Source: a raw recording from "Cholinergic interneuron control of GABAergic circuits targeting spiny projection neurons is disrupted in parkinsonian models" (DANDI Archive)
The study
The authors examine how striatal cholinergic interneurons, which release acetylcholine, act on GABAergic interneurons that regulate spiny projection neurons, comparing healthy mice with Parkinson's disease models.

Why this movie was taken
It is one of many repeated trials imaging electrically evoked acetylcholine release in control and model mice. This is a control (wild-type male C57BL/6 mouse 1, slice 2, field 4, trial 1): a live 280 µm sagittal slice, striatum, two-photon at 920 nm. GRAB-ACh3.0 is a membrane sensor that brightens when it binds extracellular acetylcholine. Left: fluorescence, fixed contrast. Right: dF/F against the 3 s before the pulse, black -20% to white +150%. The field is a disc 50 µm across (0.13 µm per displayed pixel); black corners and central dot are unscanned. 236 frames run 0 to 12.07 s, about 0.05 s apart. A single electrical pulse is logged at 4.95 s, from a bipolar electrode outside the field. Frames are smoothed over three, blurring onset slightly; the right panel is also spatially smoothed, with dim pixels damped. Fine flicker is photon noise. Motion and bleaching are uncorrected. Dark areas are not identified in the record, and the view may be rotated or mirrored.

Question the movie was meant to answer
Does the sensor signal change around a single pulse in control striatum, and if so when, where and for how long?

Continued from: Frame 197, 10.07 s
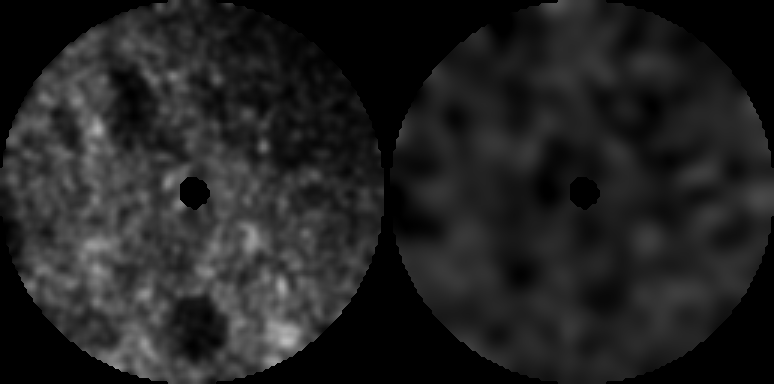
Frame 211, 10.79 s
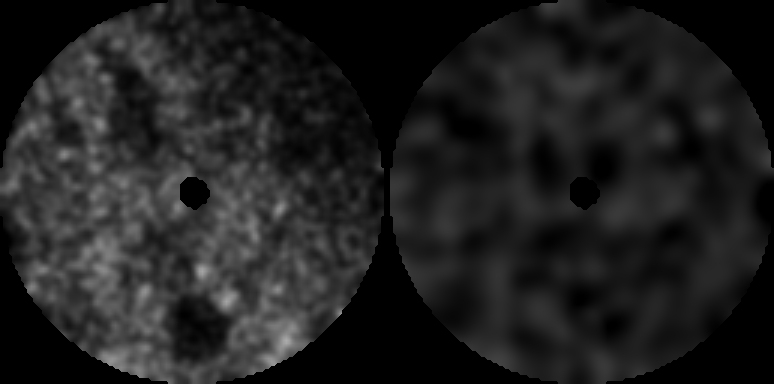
Extracellular acetylcholine stays at about its resting level to 5.8 s after the pulse, with no second synchronised release and no field-wide dip. GRAB-ACh3.0 dF/F hovers near zero across the neuropil. The faint bright patches, such as those beside the unscanned centre at about 10.4 s, are gone or rearranged within 0.1-0.2 s. That is faster than the evoked signal faded, so they are probably noise rather than small local releases, although release too weak to leave a visible tail cannot be excluded.

The dark spot beside the centre returns at the end, now with a partner on the other side, but it was absent in between. A lasting local loss of acetylcholine is therefore unlikely. The round and tapering gaps keep their places, so the same neuropil is still being sampled and the flat signal is unlikely to come from lost focus.

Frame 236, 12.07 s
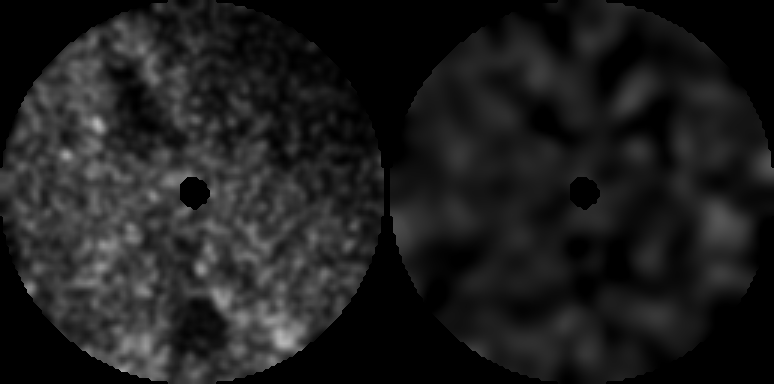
Extracellular acetylcholine stays at about its resting level to the end of the recording, 7.1 s after the pulse, with no second synchronised release and no abrupt field-wide dip. GRAB-ACh3.0 dF/F lies about 2-4% below zero by the end, reached by slow drift as bleaching would give. The last frame is patchier, with a spot near the field's edge at about 30%, but light and dark patches strengthen together. Noise is likelier than release, probably because the final frame has fewer neighbours to average; no later frame can test this.

Overall, one pulse evoked one nearly simultaneous rise across the well-labelled neuropil, peaking about 0.1 s later, halving some 0.5 s after that and fading within about 2 s. The fall was quick, then slow, then quicker again, so synchronous release followed by acetylcholinesterase breakdown explains the rise and the first fall, while lingering acetylcholine or weak continued release probably adds a shoulder. None of this was tested here with a blocker. The oval patch's identity stays open. A single control trial also cannot show how reproducible the response is or how the Parkinson's models differ.

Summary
Striatal cholinergic axons release acetylcholine into a dense neuropil, where GRAB-ACh3.0 reports what reaches the membranes and acetylcholinesterase normally clears it. For nearly 5 s the sensor showed no detectable synchronised release, only an early field-wide fade of about 7% that is probably bleaching; this does not reveal the tonic level. With the pulse logged at 4.95 s, the signal rose within about two frames across the well-labelled neuropil: about 15% near the edge and 40-50% around the centre by 4.93 s (three-frame averaging makes onset look early), then 55-85% near 5.03 s, with 110-120% beside the centre. It fell to 45-70% by 5.14 s, about 40% by 5.39 s, 34% by 5.55 s, 7% by 6.32 s and near zero by about 6.8-7.0 s. It then stayed within a few percent of baseline to 12.07 s, without a second rise or an abrupt dip. One volley from many terminals, then enzymatic breakdown, is the likeliest account of the rise and first fall. The decline slowed around 5.3-5.6 s and then quickened, so acetylcholine probably lingered for a few hundred milliseconds; no blocker tested this.

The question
Yes: the sensor signal changes around the pulse, and this trial answers when and for how long clearly, but where only partly. The frames up to just before 4.9 s show no event; 4.93-5.03 s show the rise and peak, about 0.1 s after the pulse. The response has halved by about 5.55 s, 0.5 s after its maximum; 6.32 s shows a small residue, and 6.99 s is near baseline, giving a duration of about 1.5-2 s. The response spans the well-labelled neuropil. The dim sector's own fluorescence rises by about 30%, so it seems to respond weakly, but background light could distort that; the gaps stay undecided, and release beyond 50 µm is unseen. Single trials from three other control fields also rise at the pulse, with mean peaks of about 19-83%, but halve within 0.15-0.25 s, so this trial's slow fall is not typical of every control field. One trial cannot establish reproducibility or a difference from the Parkinson's models.

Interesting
1. The neuropil brightens in place across tens of micrometres. The centre leads the edge by about one frame, but it does so in every control field examined, so scan order explains this better than a spreading front. Many terminals probably fire together (fairly confident). Faster line scans could time the onset; tetrodotoxin would test spike dependence, and glutamate or nicotinic blockers would test whether recruitment is direct.

2. The fall has a shoulder: quick to 5.2 s, slow to about 5.6 s, then quicker again in most parts of the field. Unbinding at one fixed rate cannot speed up, and inhibiting acetylcholinesterase lengthens this sensor's decay in striatal slices (PMC13449880), so lingering acetylcholine or weak continued release is likelier (moderate confidence, one trial). Repeated trials here, with an esterase inhibitor and with blockers of network recruitment, would separate these.

3. An oval patch about 10 µm long, next to the round gap, carries sensor but reaches only about 20-30% while its surroundings reach about 95%, and it stays weaker through the decay. It could be a cell body with internal sensor or a spot poorly reached by acetylcholine (low confidence). Averaged trials, a cell-body marker and saturating applied acetylcholine would separate these.

4. Neither an abrupt dip nor a rebound follows the response. Cholinergic neurons may not have paused together, or resting acetylcholine may bind too little sensor for a pause to show (absence of a large dip fairly confident, cause unknown). A muscarinic antagonist that blocks the sensor would reveal tonic binding; simultaneous recordings from cholinergic interneurons would reveal pauses.

